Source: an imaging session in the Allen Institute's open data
# Seeing a small moving patch, alone or against the flow: different cells in mouse visual cortex

A small patch of moving dots on a dark screen drove one neuron in this mouse's visual cortex on almost every showing. When the rest of the screen filled with dots, the neuron fell silent, even if those dots ran the opposite way and the patch should have stood out. A neuron in primary visual cortex did the reverse. It barely noticed the patch alone, ignored the background alone, and responded strongly when the patch moved up while the background moved down.

These two cells are extreme examples. About a tenth of the recorded neurons preferred an isolated patch, mostly without caring which way it moved. Ten neurons in primary visual cortex preferred opposite directions in patch and background, and a few others favoured opposing motion whichever way it ran. Yet opposing motion did not raise the activity of the cortex as a whole. Further cells stayed quiet until the stimulus vanished.

## The system and the experiment

When a mouse moves, the whole image slides across its retina. An object that moves by itself makes a local exception to that flow, and finding the exception requires comparing motion in one place with motion around it. Other work shows that the superior colliculus, a visual centre in the midbrain, does this. Its most superficial excitatory cells are suppressed by a surround moving with the centre and boosted by one moving against it (Barchini et al., 2018, eLife). In cortex, responses to coherent motion are spread over primary visual cortex (V1) and several higher areas, and are stronger in some of those areas than in V1 (Sit and Goard, 2020, Nature Communications).

This Allen Institute OpenScope session followed 680 excitatory neurons in a seven-month-old male mouse, using two-photon imaging of the calcium indicator GCaMP6f. There were 202 cells in V1, 152 in the anterolateral area (AL), 167 in the rostrolateral area (RL) and 159 in the anteromedial area (AM). Each area was imaged at nominal depths of about 170 and 270 micrometres, called upper and deep here. Deep cells were fewer and larger, about 16 micrometres across against 13. Their layer is uncertain. The mouse had no task and ran about 4% of the time, so this is cortex in a mostly stationary animal.

The mouse first saw small gratings that located each cell's receptive field, the part of the screen it responds to. Large drifting gratings followed, then two minutes each of grey and black. The main experiment was 2,024 one-second displays of bright dots, separated by half-second gaps that were dark, to judge from the pupil. A display was a central patch alone, roughly 25° wide, a uniform large field, or a patch on a background moving in another direction. The uniform field, which has no patch edge, stands in for a background moving with the patch. All, 60% or none of the dots shared a direction. Responses below are percentage changes in fluorescence, and "activity" means firing inferred from that fluorescence.

## Patch cells are suppressed by a background, even an opposing one

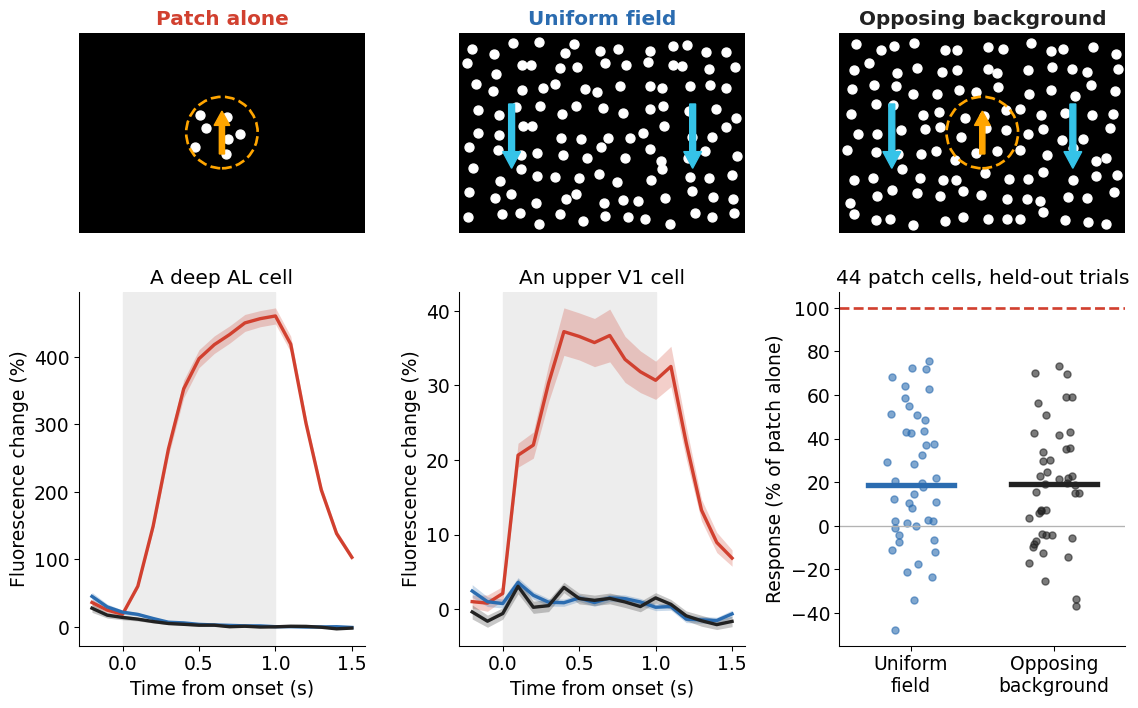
The top row sketches the displays, and the traces below use the colours of their titles. While 185 cells preferred the large displays, 71 responded to the lone patch and preferred it: 39 in V1, 15 in AM, 10 in AL and 7 in RL. Their median response was a modest 7%. The deep AL cell of the opening paragraph averaged 376% for the patch and 4% for large displays. On 388 of 396 patch trials it exceeded a level that it reached on only one large-display trial in a hundred.

Opposing motion did not rescue these patch cells. The 44 that could be identified from half of the trials all kept their preference in the other half. There, a uniform field evoked a median 19% of the lone-patch response, and a patch on an opposing background also evoked 19%. Direction inside the patch mattered little too. Dots moving in scrambled directions gave 93% of the response to coherent dots. Eleven of the 39 patch cells in V1 were tuned to the lone patch's direction, and only one of the 32 elsewhere.

The lone patch leaves the screen nearly dark, and the pupil widened by a third on those trials, so these might simply be cells that like darkness. They were not. During the two minutes of black screen, 67 of the 71 were less active than during the patch. Their preference was present by 0.2 seconds, before the pupil had begun to differ between displays. It survived when the mouse was still and when the previous trial was also a dark, patch-only one. For 47 of the cells, the surrounding mesh of axons and dendrites leaned towards the large displays, so stray light from it is a poor explanation.

The likely mechanism is surround suppression. In mouse V1, somatostatin-expressing inhibitory neurons sum excitation over a wide region and suppress pyramidal cells as a stimulus grows (Adesnik et al., 2012, Nature). Inhibition pooled from neighbours of every direction preference would act whether or not the background opposed the patch, as happened here, although in over half of the cells the remaining response still varied with background direction. No inhibitory cells were recorded, and a background adds light as well as motion. Some of the suppression could begin in the retina.

## A few V1 cells prefer opposing motion

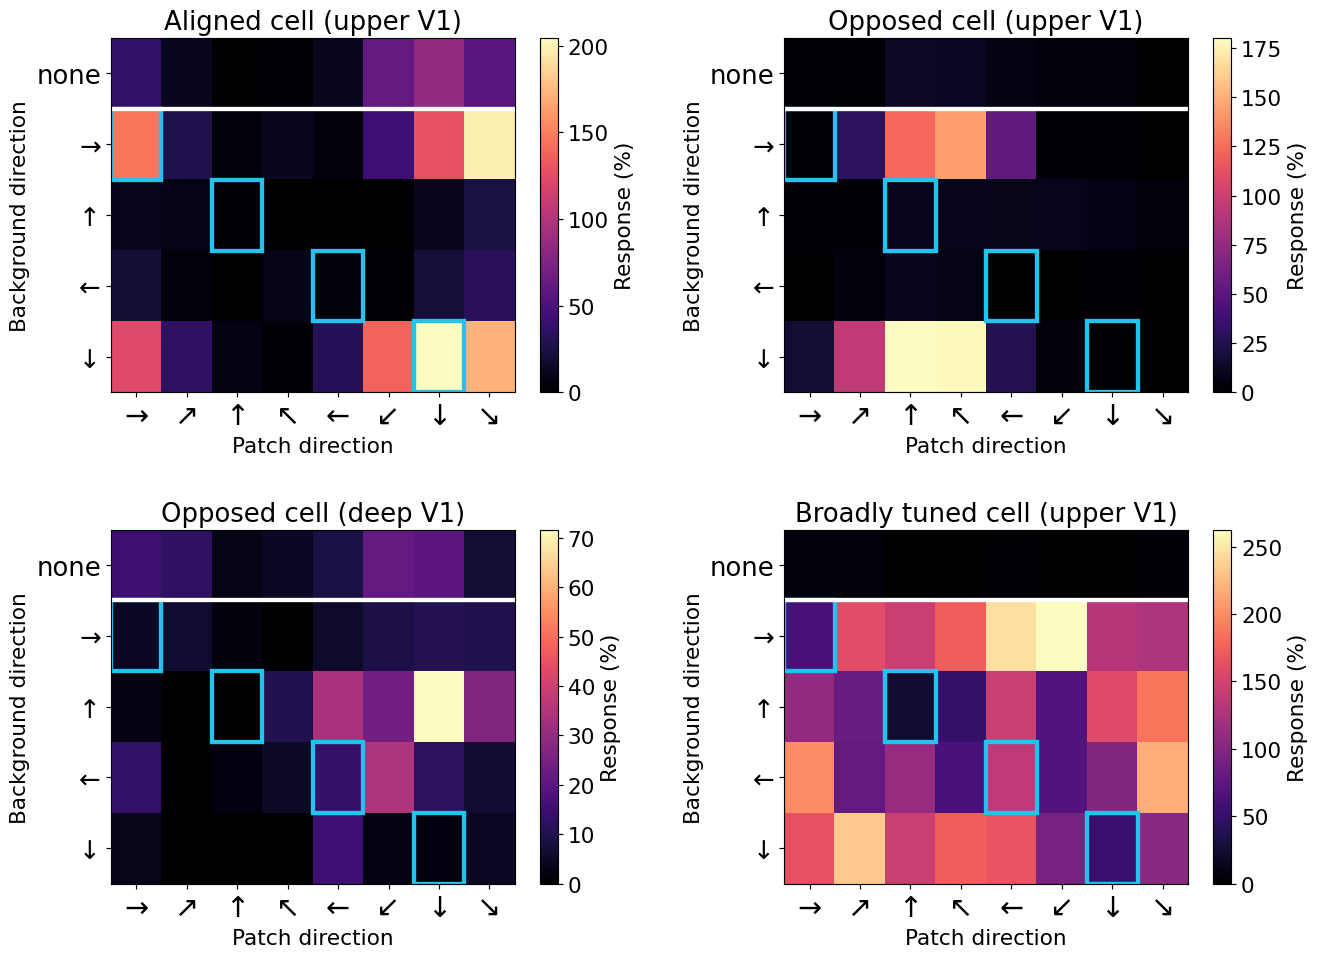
Each coloured grid shows one cell's responses to combinations of patch and background direction. The top row is the patch alone, and blue outlines mark uniform motion.

In V1, 86 cells were tuned to the patch's direction within a large display, 115 to the background's direction, and 61 to both. In 39 of those 61, the "aligned" cells, the two preferred directions lay within 45° of each other. Twelve were intermediate. The remaining ten, 5% of the V1 sample, were "opposed", with preferences more than 135° apart.

The aligned majority favoured agreement. Their median response was 5% to a preferred patch alone, 11% when the background moved with it, and 2% when the background moved against it. That is the reverse of the collicular pattern. The simplest explanation is geometric. Most V1 receptive fields lay near or beyond the patch's edge, so these cells probably saw both sets of dots and wanted the same direction from each.

Simple summation cannot explain the strongest opposed cells. The clearest one gave 183% to an upward patch on a downward background, responding strongly on 21 of 22 trials. It gave 14% to the upward patch alone, 2% to a uniform downward field and 11% to a uniform upward field. Swapping the arrangement, with the patch going down and the background up, gave 8%. The cell therefore signalled a conjunction of motions, though not strict opposition: the upward patch on a rightward background still gave 123%. A deep cell preferred the swapped arrangement. Across all ten, median responses were 2% to the patch alone, 7% with a matching background and 17% with an opposing one. Seven exceeded the sum of their responses to the two parts, though most were far weaker than the best example.

The opposition was repeatable. Cells classed as opposed on half of the trials still had preferences more than 90° apart on the other half in nine of ten cases. The relationship held early and late in the session, and when the mouse was still. Only one opposed cell was also a patch cell, about what chance predicts.

Other cells favoured opposing motion more generally. Two very active upper V1 cells, one shown in the last grid, ignored the lone patch and responded about twice as strongly to opposing as to uniform motion, with some gain for all four background directions. Averaged over directions, 13 V1 cells responded reliably more to opposing than to uniform motion, and 19 reliably less. Five AL cells also favoured opposing motion. Chance would give about one in each area.

Six of the eight doubly tuned cells in the deep V1 plane were opposed, against four of 53 in the upper plane. But three of the six were faint, the tissue around several shared their tuning, and two responded more to uniform motion overall. Cells that actually favoured opposing motion were equally common at the two depths, 7% of deep cells and 6% of upper ones. There is no good evidence here for a deep specialisation.

As a guess at mechanism, an opposed cell may receive two excitatory inputs, from neighbouring places and with opposite direction preferences, each too weak to make it fire. Together they cross threshold. Such a cell would mark a border between motions, and need not respond to an object as such. The calcium indicator exaggerates bursts, so the conjunction may be less sharp in spikes than it looks here.

## Opposing motion does not raise total activity

If cortex flagged a moving object by becoming more active, opposing motion should beat uniform motion. It did not. V1 activity during opposing motion was 0.98 times that during uniform motion, with a 95% margin of about 0.11. The ratios were 0.99 in AL, 1.08 in AM and 1.11 in RL, none reliably different from one, although AM reached a marginal 1.16 when the mouse was still. In V1, the aligned cells lost more than half of their activity, and a few cells made up most of the loss. Without the two broadly tuned cells and the clearest opposed cell, the ratio was 0.82. Relative motion changed which cells fired.

Coherence acted in a similar way. Direction-tuned V1 cells kept a median 68% of their preferred response when only 60% of the dots moved together, and 30% when none did. Total V1 activity fell only to 91% and 81%. Scrambled dots probably spread a weaker drive over cells of all preferences. AM depended more on coherence, keeping 80% and 56% of its total activity. Its cells also viewed the lower visual field, where Sit and Goard found stronger responses to coherent motion.

## AL and AM follow the background

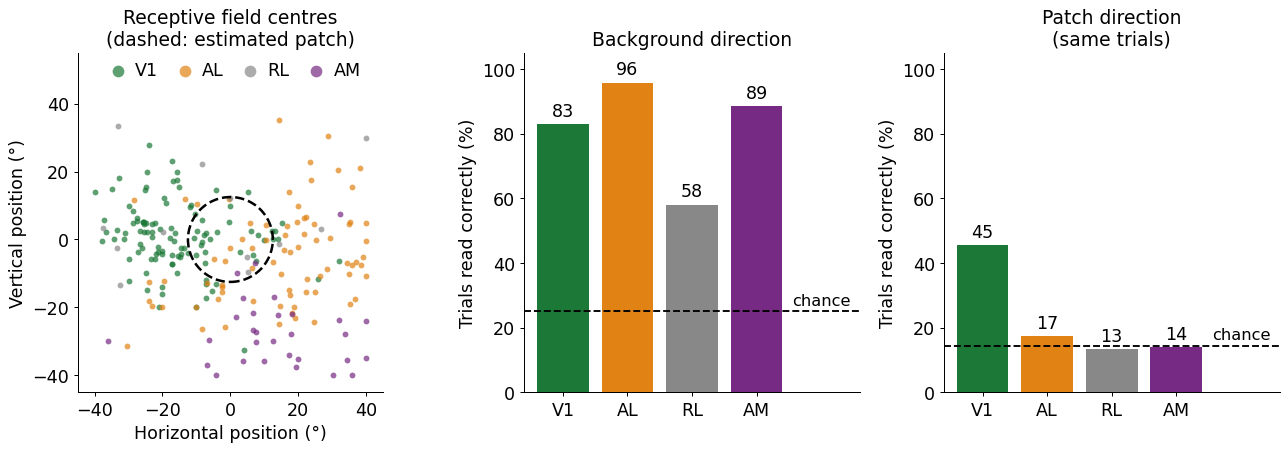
The direction of a fully coherent background could be read from 150 AL cells on 96% of held-out trials, where guessing gives 25%. Equal numbers of cells gave 89% in AM, 83% in V1 and 58% in RL. On the same trials, the patch's direction could be read from V1 45% of the time, against a chance level of 14%. AL managed 17%, and AM and RL were at chance. Single cells agreed: 102 AL cells were tuned to background direction and only 8 to patch direction. In AM the counts were 79 and 2.

The eyes drifted slightly with the background, enough to betray its direction on 56% of trials. They do not account for the cortical signal, because AL was still right on 93% of the trials where the eyes gave the wrong answer. Arousal mattered little to this code. AL's accuracy stayed between 95% and 97% through the session while the typical pupil diameter rose by two thirds and partly fell again. On the few running trials, activity in the four areas was 1.5 to 2.3 times higher.

Pooling over large receptive fields would let a wide background outvote a small patch, and this is the probable mechanism. Position is a serious rival, though. AM's receptive fields lay a median 29° below the patch's centre, so its ignorance of patch direction says little about the area. V1 and AL are a fairer pair, lying about 17° to either side. Among cells centred within 20° of the patch, 21 of 51 in V1 and 2 of 26 in AL were tuned to its direction. That favours pooling, although the maps are coarse and the eyes shifted between mapping and the dots.

AM thus contained cells that reported the patch's presence while the population carried no readable trace of its direction. The most lateral visual areas depend on input from the colliculus by way of the thalamus, but silencing the colliculus had no reliable effect on AL or AM (Brenner et al., 2023, Neuron). Pooled input from V1 is therefore the better guess for the source of these direction-blind responses.

## Endings have their own cells

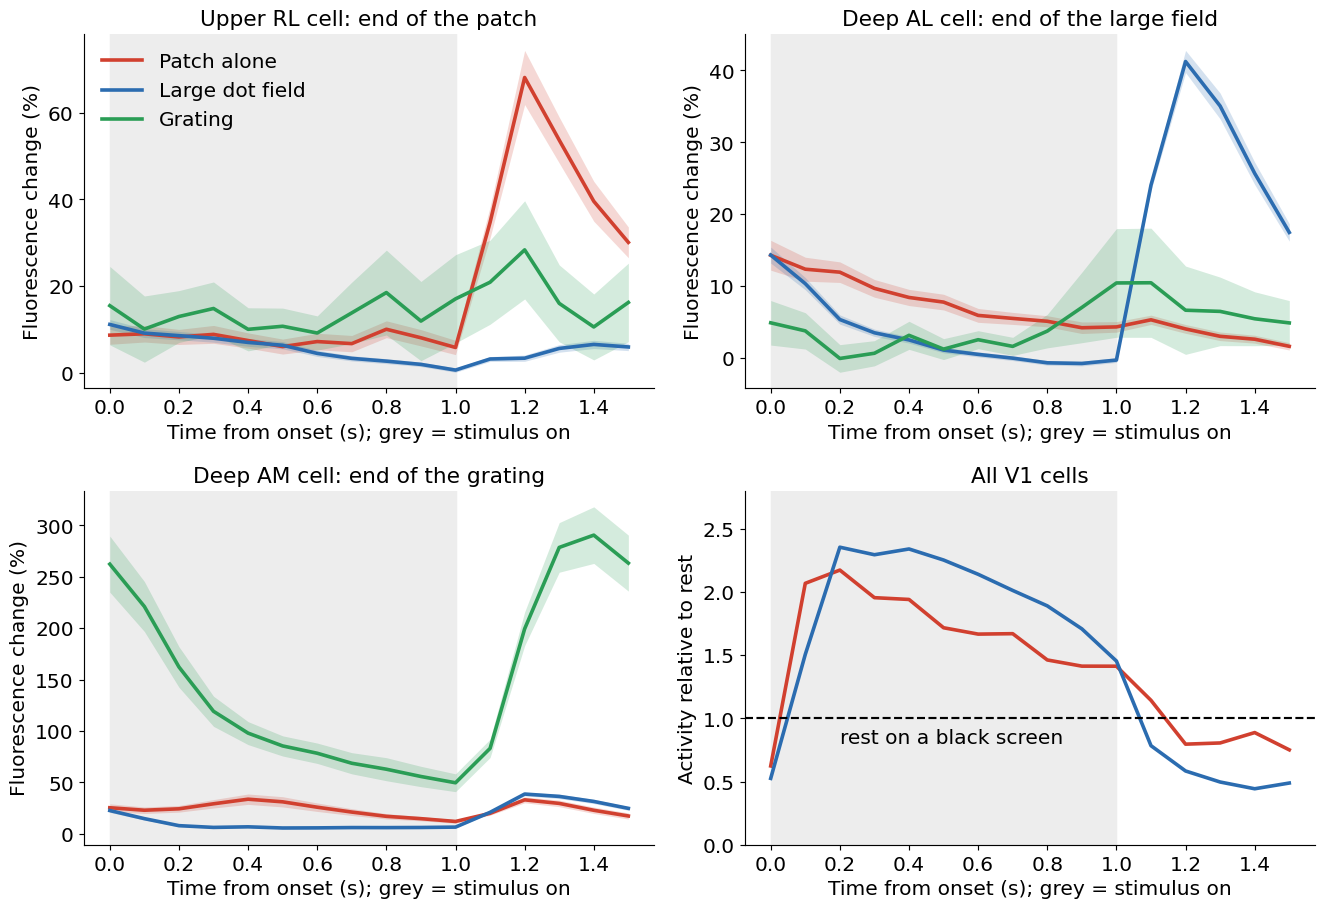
In all, 126 cells, 19% of the sample, responded when a stimulus disappeared, typically peaking 0.3 seconds later. Most responses were small, with a median of 4%. These cells made up 26% of AM, 20% of AL, 16% of RL and 13% of V1. Seventy-two responded to the end of the lone patch, 52 to the end of a grating and 36 to the end of a large dot field. One hundred passed the test for just one kind of ending and only eight for all three, although weak responses and unequal trial counts exaggerate that separation. The three example cells had clear favourites, but half of the 20 strongest cells responded to more than one kind.

Dimming alone cannot explain them. The end of the patch removes far less light than the end of a large field, yet recruited twice as many cells. Gratings gave way to grey, with little expected change in mean brightness. Only two of the 72 cells that marked the patch's disappearance were patch cells, so its presence and its loss were largely reported by different neurons.

Large gratings did little to raise mean activity. Although 81 cells distinguished their directions, activity in V1, AL and AM during a grating was 90% to 95% of the resting level on grey, give or take about 20 points. Only RL rose, to 130%. When the grating ended, activity rose to 2.8 times rest in AL and 2.1 times in AM. The upper planes of those areas showed no such rise, and a few deep cells carried much of it: three supplied 53% of the deep AL plane's activity in that moment, and three supplied 71% in deep AM.

Release from inhibition is a plausible source for some ending responses. Forty-seven cells, 40 of them outside V1, were suppressed by large dot fields, to a median 41% of their resting activity. Twenty-eight of them also had an ending response, though the two measures are not fully independent. Many other ending cells showed no suppression that calcium could reveal. Work in auditory cortex suggests that recurrent connections can generate stimulus-specific ending responses (Bondanelli et al., 2021, eLife), and this session cannot choose between the two accounts.

## Most of V1 falls below rest after large dot fields

While the ending cells fired, most other cells went quiet, as the last panel shows. Large dot fields doubled V1 activity relative to rest on a black screen. Between 0.3 and 0.5 seconds after they vanished, activity was 48% of that resting level, and 151 of the 202 cells were below their own rest. AL fell to 52% and AM to 63%, while RL did not fall.

The resting level comes from a single two-minute period, which ended with a burst of V1 activity as the mouse roused. Without that burst, V1 still fell to 56% after large fields, but its shallow dip after the lone patch all but vanished, going from 81% to 95%.

The screen was equally dark in all these cases, so the quiet depended on what had just been shown. Adaptation, or inhibition that outlasts excitation, could produce it, as could the retina's reaction to sudden darkness. Part of what looks like a response to each new display is thus recovery from the quiet left by the last one.

## The unresponsive cells were mostly in RL

Eighty cells showed no detectable response to the start, end, position or direction of anything shown. Sixty-six of them were in RL, where they made up 40% of the sample. V1 had one. These cells were alive and active, at about three quarters of the rate of the others. RL also yielded a receptive field for only 7% of its cells, against 54% in V1, and its mean activity did not rise during large dot fields.

RL still carried background direction and had its share of ending cells, so vision did reach it. The imaged part may prefer other speeds or another part of the visual field, or may be occupied with touch and movement. Poorer image quality could also contribute. One site in one mouse cannot show that RL is weakly visual in general.

## What this adds up to

In this stationary mouse, no single population stood for "a small moving thing". Patch cells in all four areas reported something small on an empty screen and largely lost it when the screen filled. A handful of cells, mostly in V1, recovered it from a moving background, some for particular pairs of directions and some more generally. AL and AM reported the background with high accuracy, and other cells marked the moment a display was gone. Moving the patch across the receptive fields would test the main guess left standing: if opposed cells detect borders, they should respond only when the patch's edge falls in the right place.

